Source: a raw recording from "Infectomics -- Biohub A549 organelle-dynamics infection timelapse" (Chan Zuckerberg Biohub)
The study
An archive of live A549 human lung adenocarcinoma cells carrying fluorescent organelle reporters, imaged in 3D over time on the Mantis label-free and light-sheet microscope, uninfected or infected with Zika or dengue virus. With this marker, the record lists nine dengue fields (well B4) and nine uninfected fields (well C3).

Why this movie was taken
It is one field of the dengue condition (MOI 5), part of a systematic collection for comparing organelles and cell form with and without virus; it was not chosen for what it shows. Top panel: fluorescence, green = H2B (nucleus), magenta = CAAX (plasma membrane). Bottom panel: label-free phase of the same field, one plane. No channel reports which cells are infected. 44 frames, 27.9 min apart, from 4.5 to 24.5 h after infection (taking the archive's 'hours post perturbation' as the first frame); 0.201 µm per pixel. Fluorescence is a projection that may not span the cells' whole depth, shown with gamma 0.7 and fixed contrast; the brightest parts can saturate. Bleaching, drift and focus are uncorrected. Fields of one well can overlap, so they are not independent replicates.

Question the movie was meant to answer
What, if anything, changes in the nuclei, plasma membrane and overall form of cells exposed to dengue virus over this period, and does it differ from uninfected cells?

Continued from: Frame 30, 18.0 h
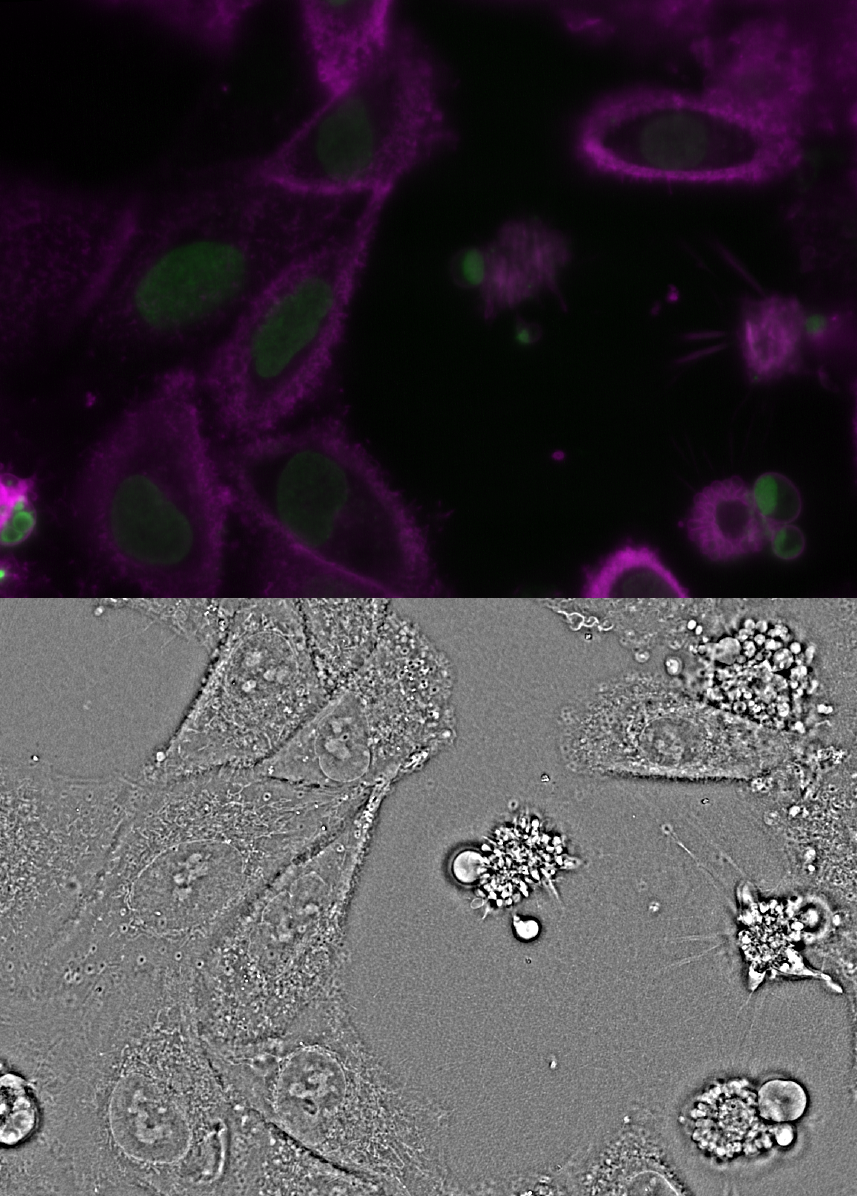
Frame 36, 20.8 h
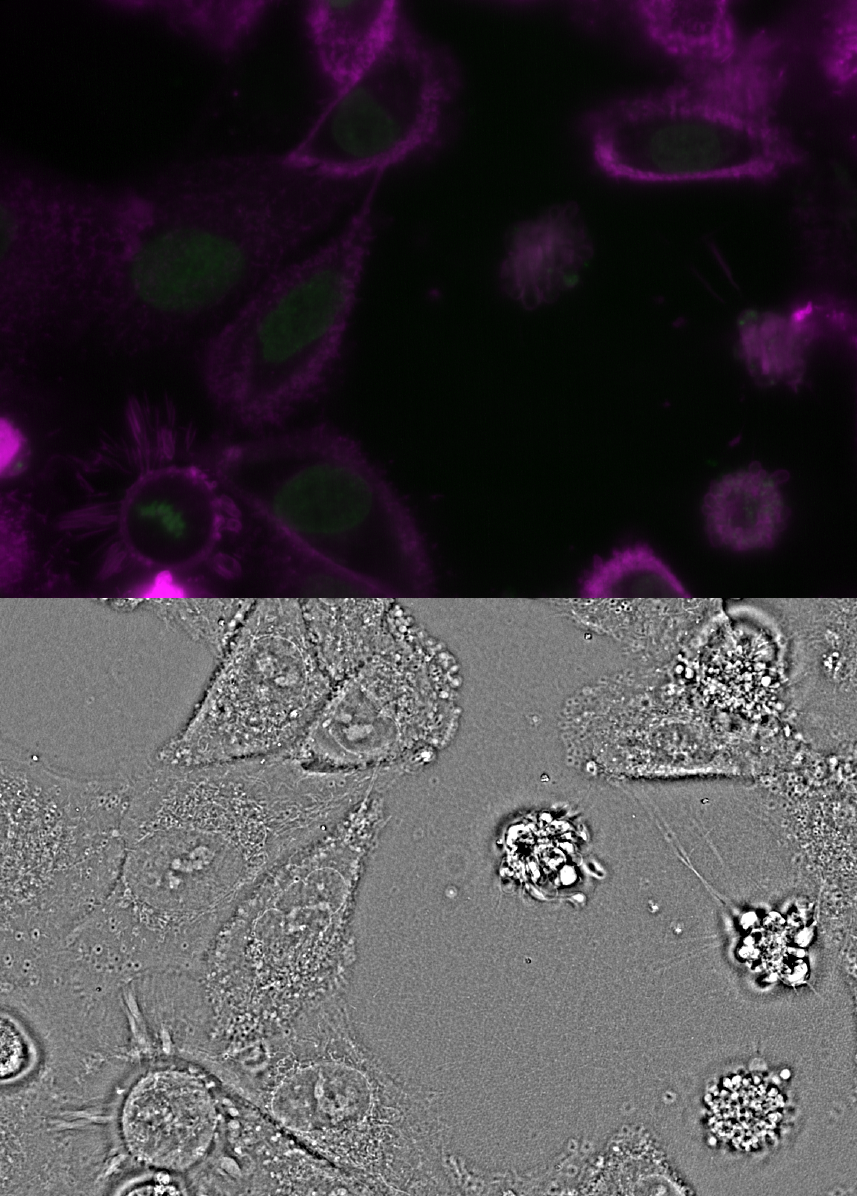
The cell at the lower left of the surviving island enters mitosis, so at least one dengue-exposed cell still cycles as neighbours die. Its H2B turns coarse and patchy by 19.4 h, fitting prophase. By 19.8 h it has rounded up, anchored by CAAX-rich retraction fibres, and its nucleoli and nuclear outline are gone. Its chromosomes form a ragged, off-centre cluster that becomes a more bar-like, uneven plate by 20.8 h, without anaphase. That suggests prometaphase moving toward metaphase; about an hour is too short to claim arrest.

The corpses lose their H2B-bearing blisters: the lower one's collapse into clumps of beads by 18.5 h, the spiky remnant's disappears by 19.4 h, and the vesicle-rich corpse draws one out on a tether. Rupture or shedding of apoptotic bodies is likely. A CAAX-bright rounded body with H2B beads appears below the mitotic cell around 19.4 h, either a newly dying cell or a drifting corpse.

The narrow cell of the former lobed pair pulls its tip away from the cell above by 20.8 h, leaving only a thin CAAX-rich strand between them.

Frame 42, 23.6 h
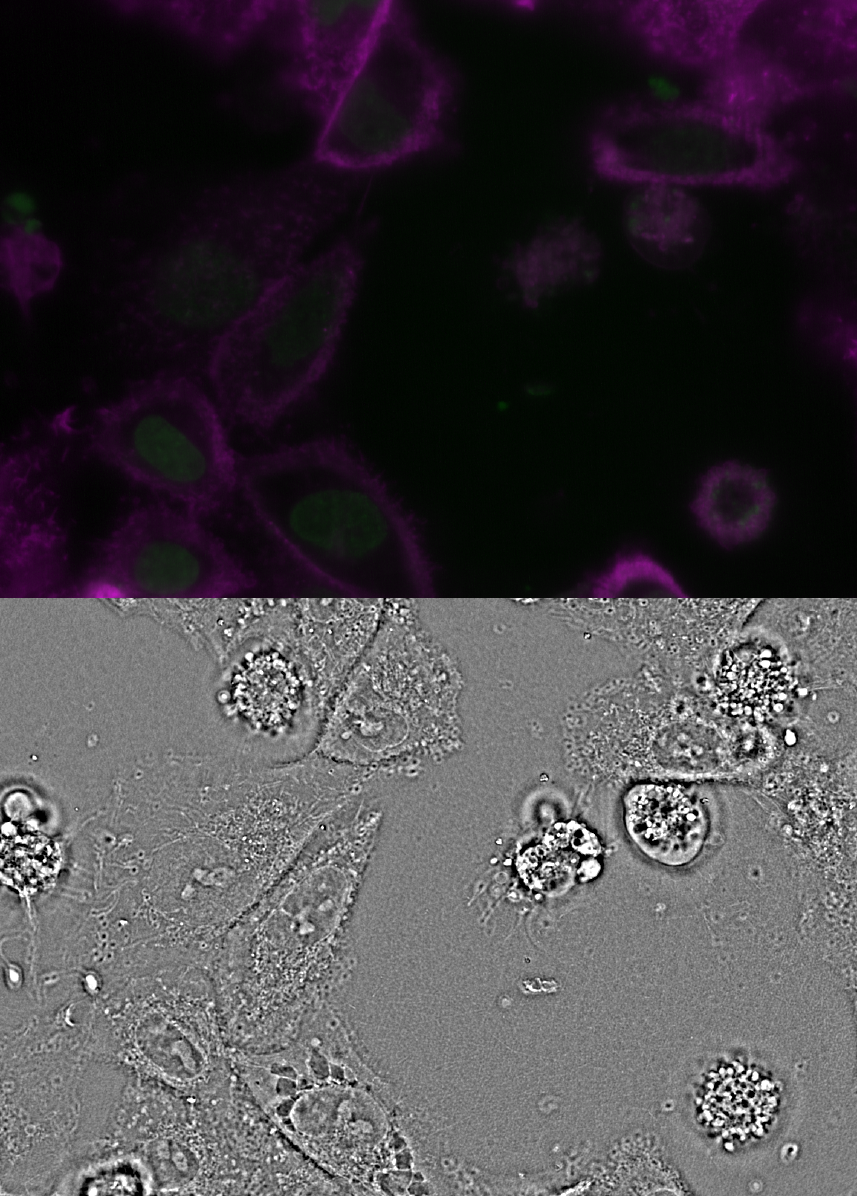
The mitotic cell divides successfully, which rules out lasting arrest, while death now reaches the previously spared left side. Its chromosomes still form a ragged plate at 21.2 h, so it stayed rounded for at least 1.4 h; several uninfected cells pass from plate to two daughters within one half-hour interval, but others take longer. By 21.7 h two daughters hold compact, lobed H2B masses inside ruffled CAAX margins, so anaphase and most of furrowing fall between frames. The daughters flatten as their chromatin decondenses into smooth oval nuclei by 22.6 h, and nucleoli are visible in phase by 23.6 h.

The cell at the far-left edge collapses into a blebbed ball by 21.2 h, turns spiky, and shows H2B-bearing blisters by 23.1 h, repeating the apoptosis-like sequence. In the upper pair, one partner is spread at 22.2 h but collapsed at 22.6 h. The other stays flat, but its nucleus turns mildly kidney-shaped around a rounded, CAAX-poor zone; an uninfected field contains a similar nucleus. Across the gap, a weakly attached corpse shifts against the wedge-shaped cell, leaving CAAX-rich strands behind.

By 23.6 h, angular dark patches surround the nucleus of the cell beside the daughters, possibly vacuoles or early stress; its H2B remains intact. Three uninfected fields hold no blebbed corpses at this age, so infection is the likelier driver, alone or with light stress.

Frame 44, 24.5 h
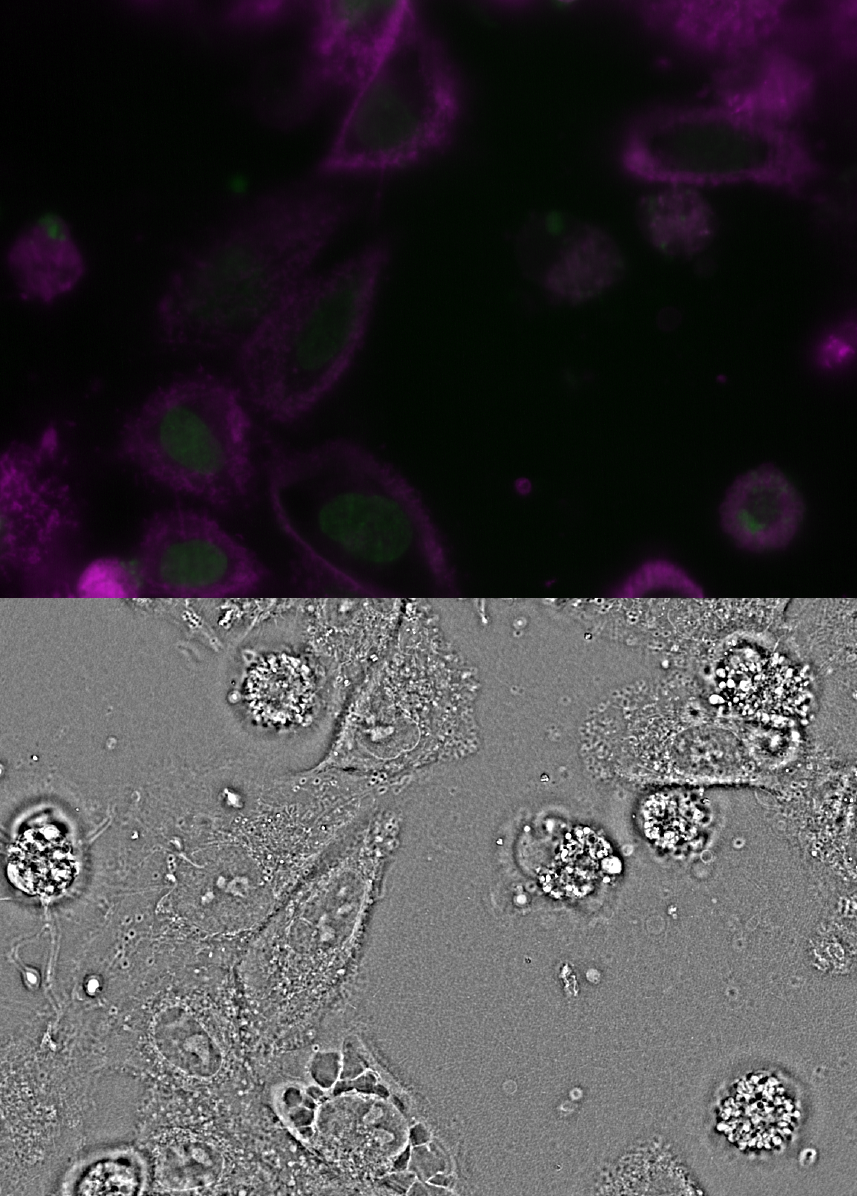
The cell beside the daughters undergoes rapid vacuolation. The dark patches around its nucleus swell by 24.0 h into large, clear compartments up to about 5 µm across, packed against one another, with only thin strands of cytoplasm between them by 24.5 h. Its H2B nucleus stays intact, at most slightly dented, and its CAAX rim continuous, so this differs from the abrupt blebbing collapse of earlier deaths. Swollen ER, as in the paraptosis-like death reported with Zika [PMC6971992], or enlarged endosomes could explain it. CAAX does not clearly outline the compartments, leaving their origin open.

The corpse under the wedge-shaped cell loses its smooth, swollen envelope between 24.0 and 24.5 h, leaving a granular remnant, probably by membrane rupture in secondary necrosis. The vesicle-rich corpse loses its fibres and swells a pale blister.

The daughters remain flat and in interphase; the common 4 µm shift is drift. By 24.5 h, death, vacuolation and successful division coexist. Three uninfected fields show division but neither blebbed corpses nor such vacuolation, while two other dengue fields also fill with corpses, so the deaths go with the dengue well; which cells were infected remains unknown.

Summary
These A549 cells crawl and remodel contacts by extending and retracting lamellae, and squeezed nuclei regain smooth outlines. From 4.5 to about 13 h, that ordinary epithelial behaviour dominates. A cell at the lower left rounds up at 9.2 to 9.6 h and respreads by about 10.5 h, probably through a division partly out of view.

Death then begins across the gap. Two neighbours collapse at 13.3 and 13.8 h, followed by others around 16.1 to 16.6 (the cell that had respread), 17.5, 21.2 and 22.6 h. Flat cells become blebbed balls within one or two frames; in several, H2B clumps or enters blisters, favouring apoptosis, with an envelope later lost as in secondary necrosis.

Survivors still function. One cell enters mitosis by 19.4 h, divides between 21.2 and 21.7 h, and forms two interphase daughters by 22.6 h. Another vacuolates from 23.6 h while its nucleus stays intact. By 24.5 h, corpses, spread survivors, daughters and this vacuolated cell coexist.

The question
The movie, read beside uninfected fields, gives a fairly clear answer about death and little about subtler change. Here little lasting change occurs through 12.4 h, then at least seven cells die, staggered from 13.3 to 22.6 h, with membrane blebbing and, in several, chromatin clumping. Two other fields of the dengue well also accumulate blebbed corpses, by about 14 to 20 h. Three uninfected fields show none through 24.5 h, only dividing cells, one pair of which stays rounded with uneven chromatin. All fade at the same rate, so the falling H2B signal is bleaching, and light alone does not explain the deaths. Surviving nuclei mostly keep their shape and nucleoli; one becomes kidney-shaped, but so does a nucleus in an uninfected field. Limits remain: one well per condition, possibly overlapping fields and no infection marker. A549 cells given the same dengue dose looked like mock cells at 28 h in another study [PMC3966871], so virus strain, or light stress acting on infected cells, may matter here.

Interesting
1. The vacuolating cell (23.6 to 24.5 h) is the one that carried a dense body in an H2B hole at 8.2 h. Continuity is fairly clear; a causal link is a guess, since dense bodies also occur in uninfected cells. The vacuoles could be swollen ER or endosomes, suggesting a non-apoptotic death route. ER and endosome reporters, viral antigen staining and caspase inhibition would test this.

2. Early deaths cluster among touching cells while the adjacent wedge-shaped cell survives. Clustering is clear but the sample is small. It could reflect local infection, shared lineage or signals from dying cells. A live infection reporter, a caspase sensor, spatial statistics across dengue fields and a dengue well without fluorescence excitation would separate these.

3. By 23.6 h a ringed body lies beside the wedge-shaped cell's nucleus, next to a corpse, and persists to 24.5 h. The survivor may have engulfed an apoptotic body, which could clear or transfer virus; confidence is low, because an overlying blister would look similar. Full 3D stacks, a phagosome marker and corpse labelling with a pH-sensitive dye would decide.

